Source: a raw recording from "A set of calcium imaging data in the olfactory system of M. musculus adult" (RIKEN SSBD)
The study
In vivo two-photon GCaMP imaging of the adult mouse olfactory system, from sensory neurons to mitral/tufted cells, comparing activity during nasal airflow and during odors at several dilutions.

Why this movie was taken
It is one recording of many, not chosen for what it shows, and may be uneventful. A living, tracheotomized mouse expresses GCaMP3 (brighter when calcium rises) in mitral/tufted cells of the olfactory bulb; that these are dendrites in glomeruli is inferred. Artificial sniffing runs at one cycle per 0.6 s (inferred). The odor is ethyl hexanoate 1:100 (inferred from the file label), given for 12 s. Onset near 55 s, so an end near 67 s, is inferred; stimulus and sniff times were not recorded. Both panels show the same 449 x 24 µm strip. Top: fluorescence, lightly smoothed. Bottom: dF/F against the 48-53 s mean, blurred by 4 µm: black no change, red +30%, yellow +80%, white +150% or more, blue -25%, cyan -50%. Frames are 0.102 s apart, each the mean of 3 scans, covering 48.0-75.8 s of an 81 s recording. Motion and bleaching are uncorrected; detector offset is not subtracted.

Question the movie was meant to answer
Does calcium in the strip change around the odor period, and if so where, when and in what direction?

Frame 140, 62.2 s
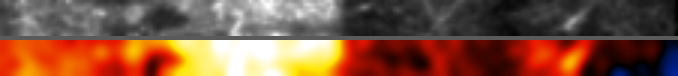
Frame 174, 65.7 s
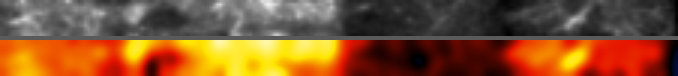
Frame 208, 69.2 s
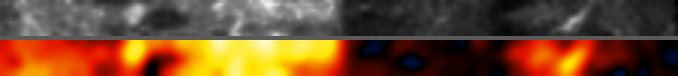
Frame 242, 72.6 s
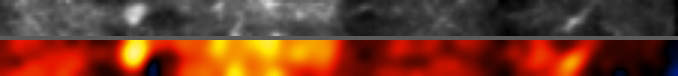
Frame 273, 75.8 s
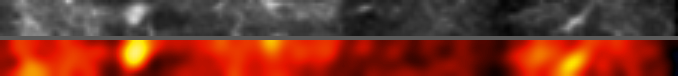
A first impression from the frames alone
A structure silent during the strongest odor drive later lights up and waxes and wanes over about 5 s, largely ignoring the sniff. Seen: at 55.3–59.0 s its site lies in the weakest zone between two responding regions. It brightens from about 59.5 s, peaks near 61.3, 66.7 and 71.9 s, and dims near 64.0, 68.3 and 74.1 s, with almost no 0.6 s rhythm although its neighbors pulse with each sniff. It outlasts the presumed odor and has a sharp, compact outline by 69–75 s. Notes: repeat trials share the late start but not the later peak times. Inference: a tufted-type cell body with slow odor-triggered bursts or a calcium oscillation, perhaps first held down by inhibition and released while the first-responding stretch fades. Three peaks do not establish a true oscillator, and focus drift could add to the rise.

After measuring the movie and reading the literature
A smell-triggered cell that answers about five seconds late
In four of four repeats in one mouse, one cell-sized spot in the brain's smell center showed no clear response of its own for about 4.5 seconds or more after the odor began, then brightened in slow, irregular swells that ignored the sniff rhythm and stayed bright to the end of the movie, about 9 seconds after the odor is thought to have stopped.

Limits first: this is one spot in one field, in four trials of one odor. No blank-air trial, red marker, depth series or cell label was available, so odor specificity, cell type and mechanism are untested.

The odor makes most of this strip of olfactory bulb light up at about 55.1 s. One spot, 10-12 µm wide, between a responding region and a dark void, does not join in on its own account: its early brightening (+24) is no more than that of the tissue around it (+29). About 4.4 s or more later it begins to glow. In the main movie it swells at 61.4, 66.6 and 71.7 s and fades at 63.8, 68.3 and 74.3 s, and removing the surrounding signal leaves these waves intact.

The late start is the firmest part. It occurs in 4 of 4 trials, with fitted onsets of 59.5-60.5 s and a rise over ten times any pre-odor excursion. The sniff rhythm is 7-10% of the signal in neighboring tissue but 0.7-1.5% here. The spot is still bright when the movie stops, about 9 s past the presumed odor end.

The rhythm fails: three 5 s swells appear in 1 of 4 trials, and timing is not shared (p = 0.18). 'Slow irregular waves' is accurate.

Could movement do it? Shifts correlate with the signal in some trials, most in trial 7 (up to 0.88), where they reach 1 µm. But even a 2 µm shift would change the spot by at most 34 units, against waves of 87-114, and its outline is the same in all trials. Depth was not measured, so focus drift keeps about 7%. Averaging, smoothing and display scaling cannot create changes lasting seconds in one spot.

It is most likely one cell body. That it is tufted is inference. Was it first inhibited? Its slow fluctuations become quieter than any equal pre-odor window in 3 of 4 trials, but not in the main one, and the fall in level depends on how much background is subtracted. Release from inhibition and plain late excitation are about equally likely.

The nearest paper opened, PMC4219419, already shows slow and persistent responses to 15 s odors in mitral cells and glomerular interneurons, with fast, adapting tufted cells. Inhibited and offset border cells are known too (PMC3578271), and somata without respiratory rhythm (PMC6397951). What remains is the combination in one cell: a five-second delay, irregular waves and persistence. It would matter more if the cell were shown to be tufted. The source paper could not be read.

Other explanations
1. Delayed excitation or slow network recruitment without prior inhibition, ~40%, as likely as release. For: with ring weights of 0.5-0.7 the mean level does not fall in trials 6 and 7. Against: quieter fluctuations early in 3 of 4 trials.
2. Axial drift, ~7%. For: z is unmeasured; lateral shifts correlate with the trace in some trials; a far-right shift of about 2 px accompanies odor onset in trials 7-9. Against: no consistent sign across trials; sharpness of other regions does not follow the trace consistently (-0.52 to 0.65); waves are confined to the spot; footprint fixed.
3. Lateral motion alone: rejected, at most 34 of 87-114 units even for a 3 px shift.
4. Neuropil bleed-through: rejected for the late waves (~1%), as the ring falls while the spot rises. It probably explains the early rise.
5. Spontaneous activity unrelated to odor, ~5%. For: small slow bumps before the odor. Against: all four starts fall within about 1 s and are over ten times the largest pre-odor excursion. No blank trial.
6. OFF response as sole cause: rejected, since the rise begins about 7 s before the presumed end. An added offset component is possible: in trials 6-8 a trough at 67.2-68.3 s precedes the late high, but trial 9's is at 64.7 s.
7. Astrocyte, ~5%: slow calcium fits; expression is stated to be mitral/tufted.
8. Indicator near-saturation hiding sniffs on the plateaus: possible; it cannot explain the late start.

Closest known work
PMC4219419 (opened): NEAREST. Mouse bulb somata, GCaMP3/5, two-photon, 15 s odor. Same: mitral cells and glomerular interneurons show slow rise, slow decay or persistent increase; only ~25% peak within 3 s; some mitral responses start late in the stimulus. Differs: tufted cells adapt quickly with no off responses in almost 1000 cell-odor pairs; glomerular interneuron latencies are normally <0.5 s. LEFT AS NEW: one border soma with a 4.4-6.3 s start repeated in 4/4 trials, irregular several-second waves, almost no sniff rhythm and post-odor persistence; the combination was not described in the passages read.
PMC3578271 (opened): juxtaglomerular ON, OFF and INHIBITED cells at glomerular borders. Same: place, odor suppression. Differs: OFF latency follows odor duration; this cell starts before the presumed end.
PMC6397951 (opened): juxtaglomerular onset latencies spread over ~150 ms; no respiration coupling seen in somata (so weak sniff rhythm is known); slow-rising wide-field signals peaking long after offset.
PMC6597857 (opened): artificial inhalation; inhalation-linked suppression in 9% of mitral and 2% of superficial tufted responses.
PMC3610170 (opened): anesthetized and awake mitral/tufted dynamics; no such cell in the passages read.
PMC6620393 (abstract only): vasopressin cells, resembling superficial tufted cells, mainly inhibited in slices.
PMC4254087 (abstract only): rat mitral bursts >100 s, far slower.

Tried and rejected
A regular ~5 s oscillation: 1 of 4 trials; common timing p = 0.18.
Neuropil contamination as cause of the late waves: rejected by the ring and beta maps.
Lateral motion: tested again with worst-case 3 px shifts; too small.
Focus change, by sharpness of other regions: no consistent relation, but this is only a proxy.
A second delayed structure at x~275, y~3 (correlation maps, trials 6 and 9): it jumps at 55 s and keeps the sniff rhythm.
A robust initial dip: depends on the subtraction weight.
A common trough at odor end: 3 of 4 trials only.
First drift script failed on a library argument and was rerun.
Display processing: frames average 3 scans (0.1 s), and light smoothing and fixed contrast were applied. None can create changes over seconds in one spot. Averaging could trim a fast signal, but neighbors pass through it with 7-10% sniff modulation. The measurements use the gray panel, with gamma 0.8 undone, so the dF/F baseline choice cannot produce the effect. The excerpt starts at 48 s and stops at 75.8 s, so longer spontaneous cycles and the true end of activity are unseen.

